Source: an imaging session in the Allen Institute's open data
# A repeated picture moves the inhibitory cells of visual cortex toward their blank-screen state

In the visual cortex of this mouse, many inhibitory neurons near the surface were far more active when there was nothing to see. They fell back when pictures began to flash, and a smaller, deeper group took over. The balance between the two groups then kept moving. While one picture repeated, the deeper cells faded and the superficial cells climbed, so that in twenty seconds the circuit went about a quarter of the way back to its blank-screen state. A new picture pushed it away again.

This could be mistaken for mounting expectation of reward. But halfway through the hour the mouse abruptly stopped working, and the drift carried on, at least over the first twelve seconds of each picture. Changes that she ignored still reset it. The inhibitory network seems to track how long the scene has stayed the same, whether or not the animal acts on it.

## The circuit and the experiment

Cortical inhibitory neurons inhibit one another as well as the excitatory cells. From other work, somatostatin (SST) cells respond well to large, high-contrast stimuli, whereas VIP cells prefer weak ones, and the two types inhibit each other (Millman et al., 2020, eLife). In auditory cortex, SST cells also strongly inhibit the NDNF cells of layer 1 (Abs et al., 2018, Neuron). Parvalbumin cells form a further major class. A stimulus can therefore change which cells supply inhibition, as well as how much there is.

Here all inhibitory classes carried the calcium indicator jGCaMP8s, with nothing to tell them apart. Eight planes of primary visual cortex, from 30 to 296 µm deep, were imaged about 9.5 times a second in a four-month-old female. They spanned layer 1 and layer 2/3. Of 597 cell bodies, 436 are described; nearly all the rest lay too close to the edge of a slowly shifting field. Activity is fluorescence relative to baseline (ΔF/F), and a "point" is one percentage point of it. Errors are standard errors within this one session.

The mouse was at the last training stage of a change-detection task. One of eight natural pictures flashed for 250 ms every 750 ms, and licking when the picture changed earned water. Changes came 7.5 to 58 s apart, and no flashes were omitted. Five minutes of blank grey screen preceded and followed the hour-long task. A 30 s film then played ten times.

For 33 minutes the mouse reported 112 of 123 changes, not counting five warm-up changes with free water, though she also often licked too early. After earning about 0.8 ml she reported only 3 of the remaining 154. She remained active throughout, running for 87% of the session and averaging 47 cm/s.

## 1. Two groups trade places when the pictures start and stop

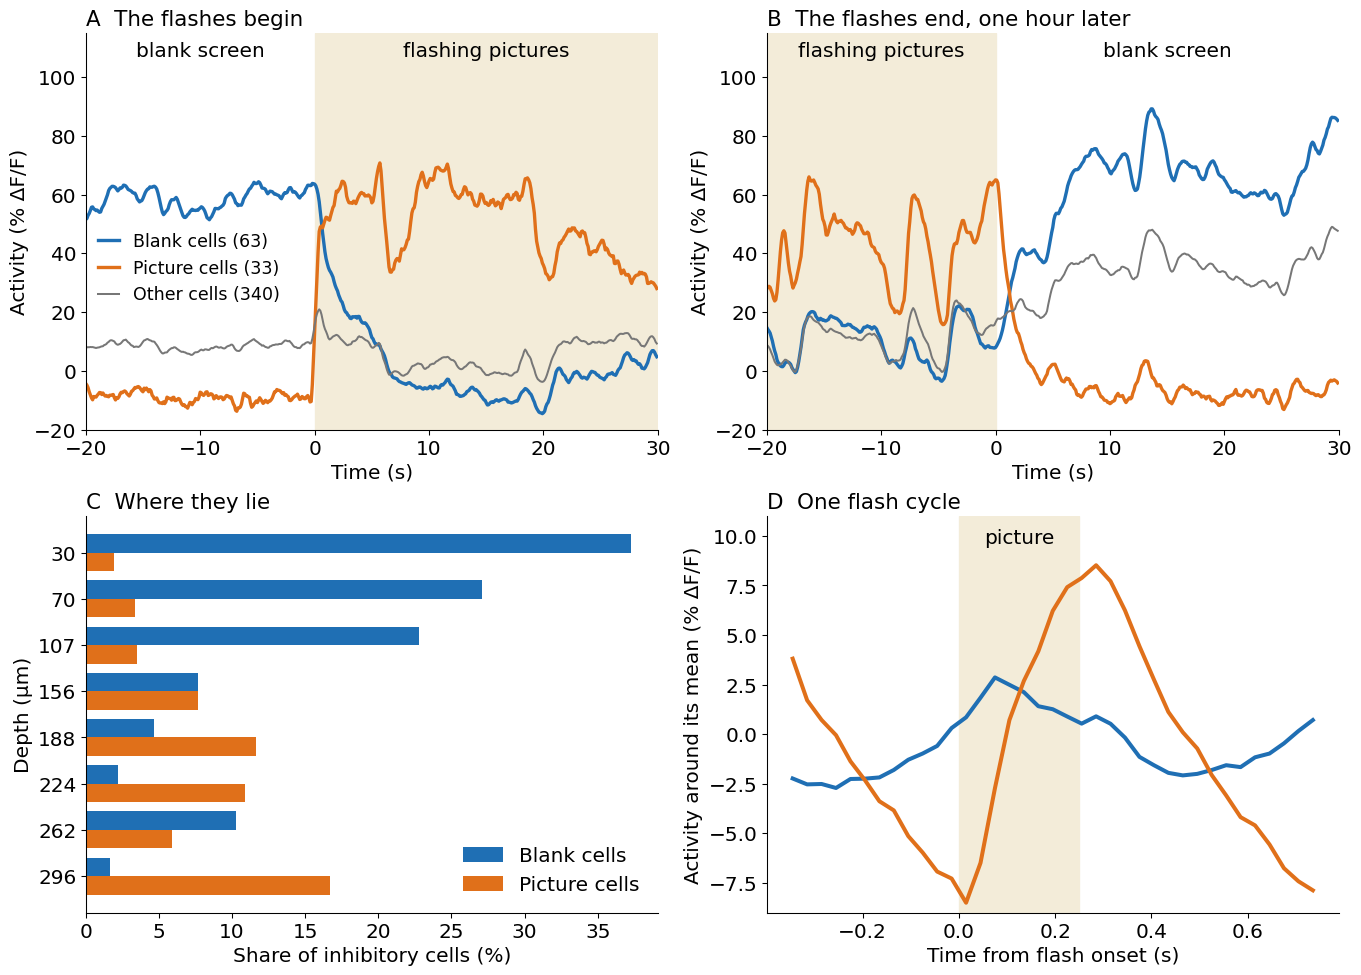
Cells that fell when the flashes began tended to rise when they ended an hour later, and the reverse (correlation across cells −0.64, comparing only moments of running). At one end of this continuum, 63 cells (14%) clearly preferred the empty screen at both transitions. I call them blank cells. At the other end, 33 picture cells (8%) clearly preferred the flashes. Both groups shifted by a median of roughly 40 to 45 points (panels A and B). Arbitrary pairs of moments within the task typically produced no apparent blank cells, and more than four only about 1% of the time. The later findings rest on other parts of the session than these two transitions.

The groups lay at different depths (C). Blank cells made up 37% of the cells at 30 µm and 2% at 296 µm, while picture cells went from 2% to 17%. When the flashes ended, picture cells went quiet with a time constant of 1.3 s, and blank cells rose over several seconds. That rise spread well beyond the blank cells: 226 cells rose and only 39 fell. The start of the task was more even, with 79 moving each way.

The groups also took turns within each flash cycle (D). Most of the population (84%) responded to the flashes, beginning within about 50 ms. About half (53%) still did after subtracting the entire signal of the neuropil, the surrounding mesh of labelled processes. Picture cells rose by 11 points and peaked at 0.29 s, just after the picture vanished. Blank cells were already rising beforehand, peaked at about 0.1 s, and declined while the picture was still on. Of the 63 blank cells, 45 rose in the quarter second before a flash. No picture cell did.

VIP cells are known to ramp up between familiar pictures in this task (Garrett et al., 2020, eLife). My guess is that blank cells are a mix of VIP and layer 1 cells, and that picture cells are largely SST cells that inhibit them. In support, the two groups' fluctuations during the task were opposed (correlation −0.40) after allowing for picture, repetition and running, though only weakly once the mouse had quit (−0.17). No cell type or connection was identified here, however.

## 2. Repetition tilts the balance for twenty seconds or more

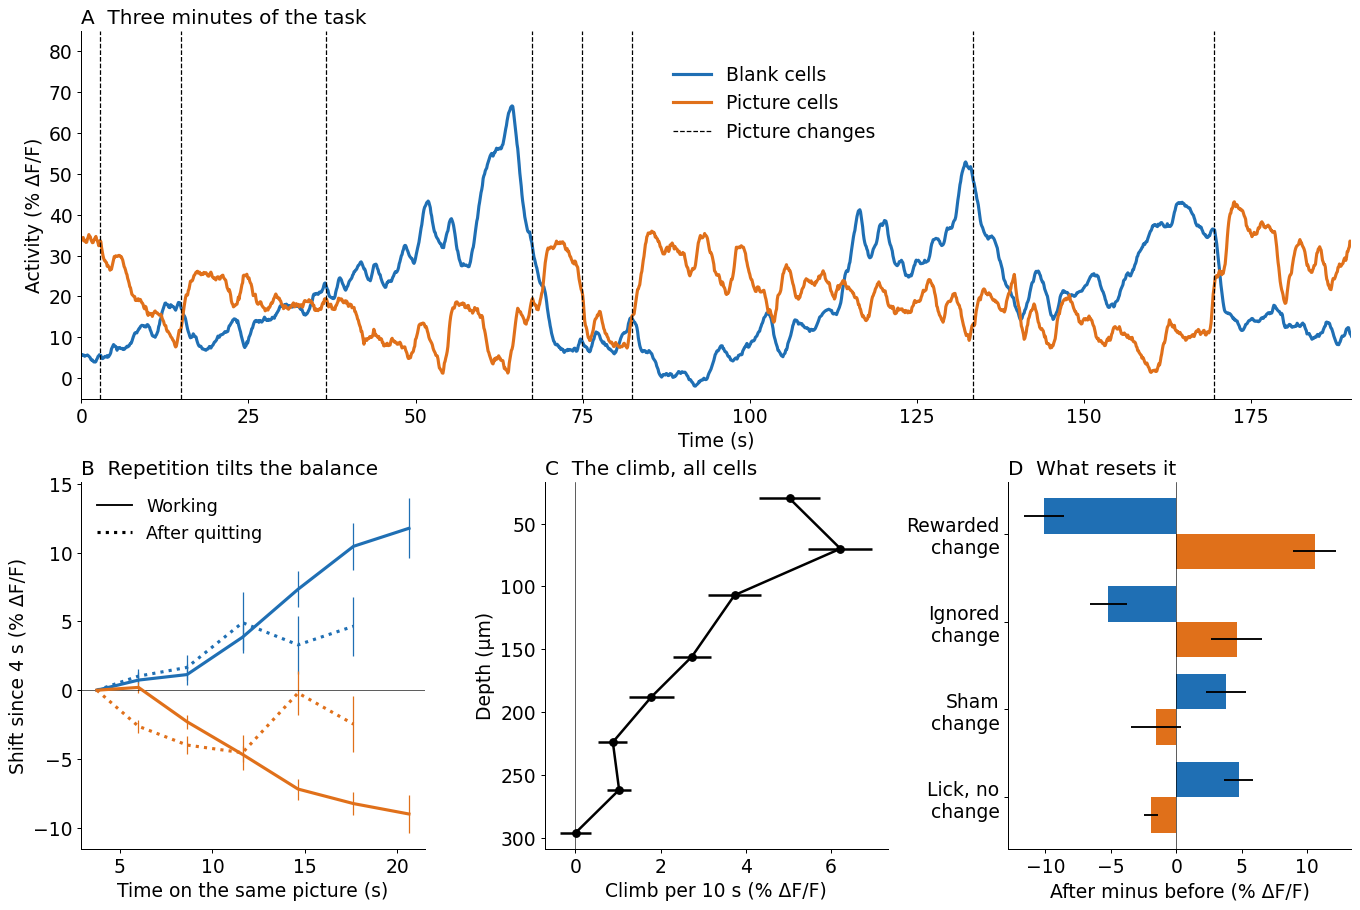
Between 3 and 22 s after a picture first appeared, blank cells gained 7.5 ± 0.9 points every ten seconds and picture cells lost 6.2 ± 0.6, allowing for running (A shows a clear stretch, B the averages). All 63 blank cells drifted upward, and 29 of the 33 picture cells drifted down. Taking all cells together, the climb was 5 to 6 points per ten seconds in the top two planes and dwindled to nothing at 296 µm (C).

The drift had a definite direction. The more a cell preferred the blank screen, the more it climbed during repetition (correlation 0.74, higher than in any of 2,000 shuffles). This held among the 340 cells in neither group (0.60), and the relation was positive in every plane. The groups did not simply inherit it from the neuropil. That signal rose slightly around both groups, while their cell bodies moved in opposite directions.

Early licks postponed changes, so long runs of one picture were also runs of failure, and frustration is a rival explanation. But the number of fruitless licking bouts added nothing to elapsed time. After the mouse quit, in runs without any lick, blank cells still gained 4.5 ± 1.2 points per ten seconds and picture cells lost 3.5 ± 1.3. Long runs were scarce by then, and the evidence beyond about 12 s is weak. Between 3 and 12 s, the drift was about as fast as during work: blank cells gained 5.9 points per ten seconds against 7.2, and picture cells lost 8.5 against 7.9. Nor did blank cells signal an urge to respond: their level predicted a premature lick on the next flash no better than chance.

During ten seconds of continuous stimulation, most SST cells are known to weaken while VIP and parvalbumin cells strengthen (Heintz et al., 2022, Nature Communications). This session shows a similar opposition building across separate brief flashes. A plausible mechanism is that excitation of the picture cells adapts, loosening their hold on the cells above. That may not be the whole story. In the 12 longest runs, blank cells gained a further 8 ± 2 points beyond 22 s, when picture cells had levelled off. A slowly growing input to the superficial layers may also contribute.

## 3. A new picture resets the tilt, even when it is ignored

After about ten seconds or more of one picture, a rewarded change lowered blank cells by 10.1 ± 1.6 points and raised picture cells by 10.6 ± 1.6, measured some three seconds later (75 changes; panel D above). A third to a half of the picture cells' rise was attributable to the sprint that followed each drink.

Changes that the mouse ignored, with no lick and no water, lowered blank cells by 5.2 ± 1.4 points and raised picture cells by 4.6 ± 2.0 (54 changes). At 20 sham changes, when a change was due but the same picture appeared, blank cells went on climbing by 3.8 ± 1.5 points. They also climbed through unrewarded licks. So neither licking nor the mere passing of time reset them. After shorter runs, an ignored change left blank cells almost unmoved, although picture cells still rose by about 5 points.

The reset was the second of two steps. On the changed flash itself both groups responded more strongly, and the population response roughly doubled. In all, 216 cells responded more to a change than to the preceding repeat, and only one responded less. Blank cells fell only afterwards. This sequence would follow if a new picture recruits unadapted excitatory cells, which briefly excite many interneurons and then sustain the picture cells.

Allowing for running, picture cells rose equally after rewarded and ignored changes. Blank cells fell further after rewarded ones, and by about 9 points even after short runs. This may owe something to reward, but those changes also interrupted a higher level of activity.

## 4. The superficial cells also surge together

Single runs of repeats were much less smooth than the average. Blank cells produced 28 large collective surges during the task, most of them while the mouse was working, with a median height of 37 points and a width of 9.6 s at half height. A typical surge lifted 76% of blank cells and 48% of the unclassified cells more than a standard deviation above their usual level, compared with 15% of cells at an ordinary moment. Picture cells meanwhile dipped by 10 points. Running speed at the peak was ordinary, at 47 cm/s.

Twenty of the 28 peaked more than 12 s into a picture, in stretches that made up only 23% of the task, and about half began there. Much of this concentration follows from the climb itself, because a fluctuation on top of a high level more easily counts as a surge. Randomly timed fluctuations riding on the average climb would put half of the peaks in those stretches. Likewise, about three quarters of the surges came during the three pictures that held blank cells highest.

A stale scene thus raises the level from which surges start, but there is little evidence that it triggers them. My guess is that they are bursts of arousal-related input to the superficial layers. No pupil measurement was available to test this.

## 5. Each picture sets its own level of inhibitory activity

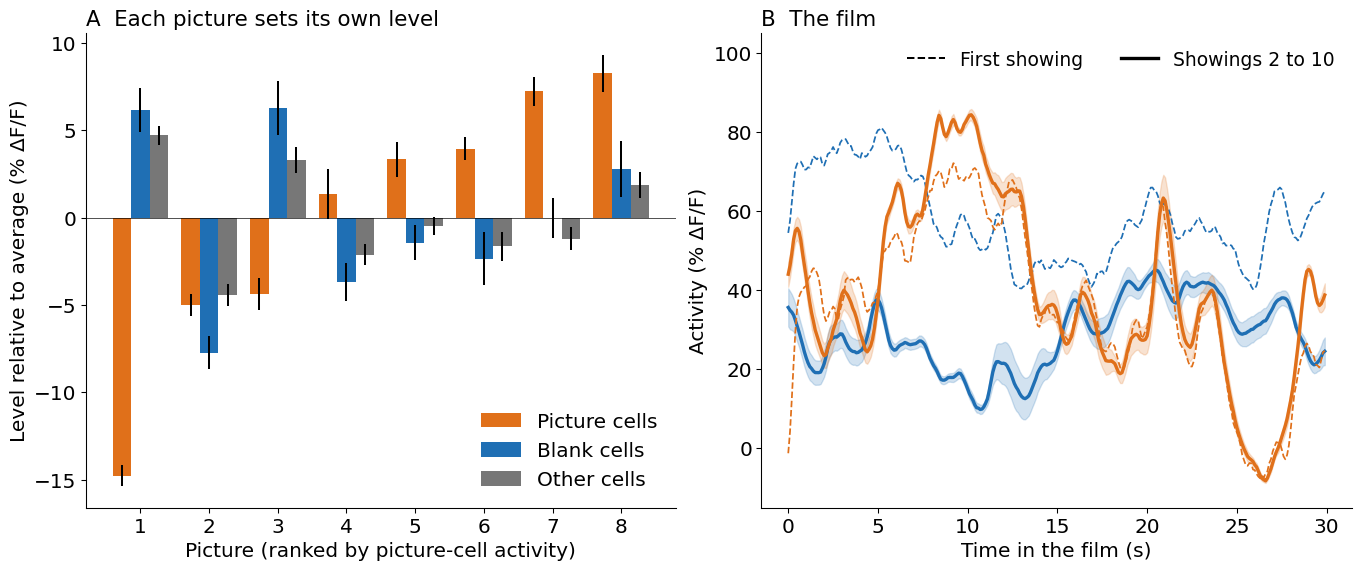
Which picture was showing affected the sustained level of 433 of the 436 cells. The median cell differed by 17 points between its highest and lowest picture, against a ripple of about 3 points with each flash. From the fourth flash onward, the population identified the picture on more than 99% of held-out flashes.

This precision did not require sparse responses. The typical picture cell gave more than half its best response to six of the eight pictures. Yet the 33 picture cells alone identified the picture on 94% of all flashes, against 60% for the same number of blank cells.

Preferences were lopsided (A). The picture that drove picture cells least, number 1, produced the highest level in 152 cells. Together with number 3, another weak one, it accounted for the highest level in 59% of the population. Many interneurons may thus "prefer" a picture because it inhibits them least. A simple seesaw is not enough, though. Picture 2 lowered both groups, and across all eight the two groups' rankings were unrelated. Each group probably also receives its own tuned excitation.

The previous picture seemed to linger. On the first flash after a change, the pattern of fluorescence still matched the old picture 95% of the time. This is probably not memory. The old pattern faded with a time constant of 1.6 s, close to the picture cells' decay when the flashes ended, and the fresh rise on that same flash already identified the new picture 92% of the time. Slow calcium signals could explain it, and they must also contribute to the sustained levels.

## 6. The film's first showing recruits both groups at once

The highest population activity of the whole session came 5.6 s into the first showing of the film. Of the 436 cells, 307 were more active in that showing than in any of the next nine, where chance would give about 44. They included 55 of the 63 blank cells but only 7 of the 33 picture cells (B).

Blank cells were already near 50% ΔF/F while the mouse ran on the preceding grey screen. They rose further at film onset and averaged 58%, against 29% in later showings. The excess lasted through the film's final 20 s (52% against 30%), whereas the task's first flashes had brought them down within seconds. Unclassified cells went from 47% to 30%. Picture cells traced nearly the same course every time, averaging 37% at first and 40% later. The mouse ran only slightly faster during the first showing (67 against 59 cm/s).

Active picture cells therefore do not always suppress blank cells, and repetition does not always raise blank cells. VIP cells are known to be driven by novel pictures and suppressed by familiar ones (Garrett et al., 2020), so surprise at the film may have overridden the usual inhibition, although the mouse may have seen it on earlier days. This was a single event, and general arousal would explain it equally well.

## 7. Running moves both groups the same way

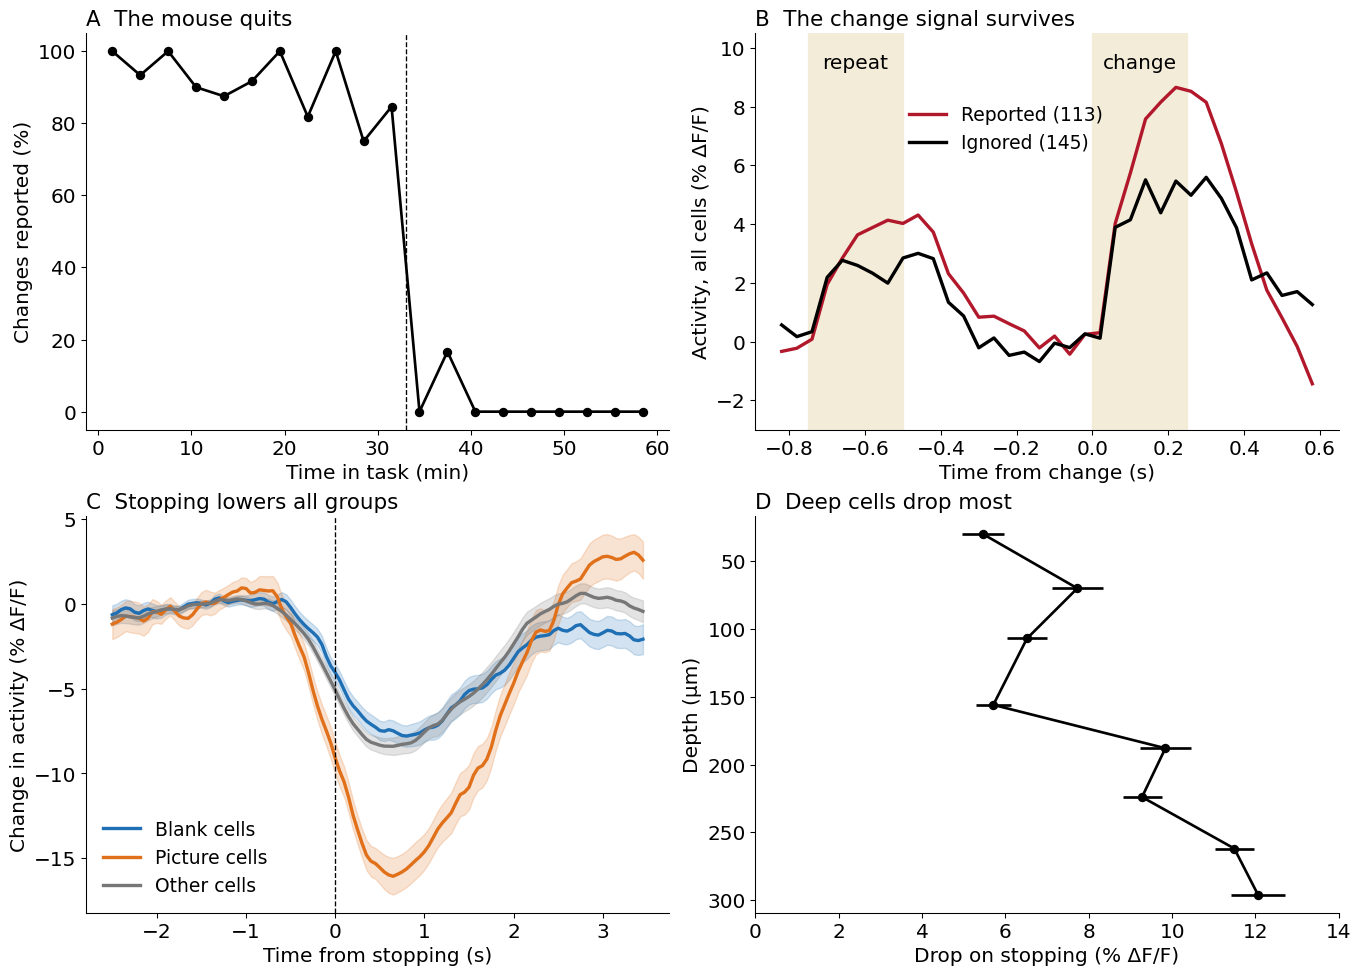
After quitting, the mouse made 139 brief stops without licking. At these stops 389 cells (89%) lost activity and only 10 gained, trailing the fall in speed by about a quarter of a second. Picture cells dropped 15 points and blank cells 7.5 (C). The drop grew from 5.5 points at 30 µm to 12 at 296 µm (D), opposite to the depth gradient for repetition. The neuropil dimmed too, with a similar gradient, but the drop persisted in 330 cells with that entire signal subtracted. The delay and the dimming of the neuropil argue against cell bodies simply slipping out of focus.

Picture cells responded to a flash with 11.5 points during running and 6.6 at rest. On the blank screen, stopping cost them only 3 to 4 points. Running thus seems to amplify their visual drive. This fits reports that locomotion raises the activity of all major interneuron classes during visual stimulation, while its effect on SST cells depends on visual input (Pakan et al., 2016, eLife). It also separates running from the slow tilt, which moved the groups in opposite directions.

## 8. The change signal outlasts the mouse's interest

Performance collapsed within about a minute (A), but the inhibitory cells went on distinguishing changes from repeats (B). While she worked, the population response was 7.4 points for a reported change and 3.8 for the preceding repeat. After she quit, the figures were 4.8 and 2.3, still a doubling. Both responses were smaller, but flash responses had been shrinking gradually for much of the hour, so this cannot be assigned to motivation alone.

Picture cells responded to repeats just as before (11.2 and 11.1 points). The blank cells' ramp before each flash was also unchanged (2.2 and 2.3 points), which suggests recovery from the last flash, or automatic timing, more than preparation to act. Their overall level did step down, by about 5 points after allowing for running and repetition. That was unusual compared with other moments in the hour, and may reflect the loss of a motivational input. With one transition and a drifting field, it remains tentative. The mouse's failure to respond probably arose downstream, since the evidence for a change was still present here.

## What this suggests

In this mouse, the inhibitory cells of upper visual cortex varied in two separable ways. Running raised nearly all of them together, most strongly at depth. Visual history shifted activity between them, toward a deeper minority when a picture was fresh and toward the surface when it was stale or absent.

If the guessed identities are right, a long-unchanged scene would gradually relieve excitatory dendrites of SST inhibition and hand control to VIP and layer 1 cells. That might keep the cortex sensitive to whatever comes next. Excitatory cells were not recorded, so this consequence remains untested.

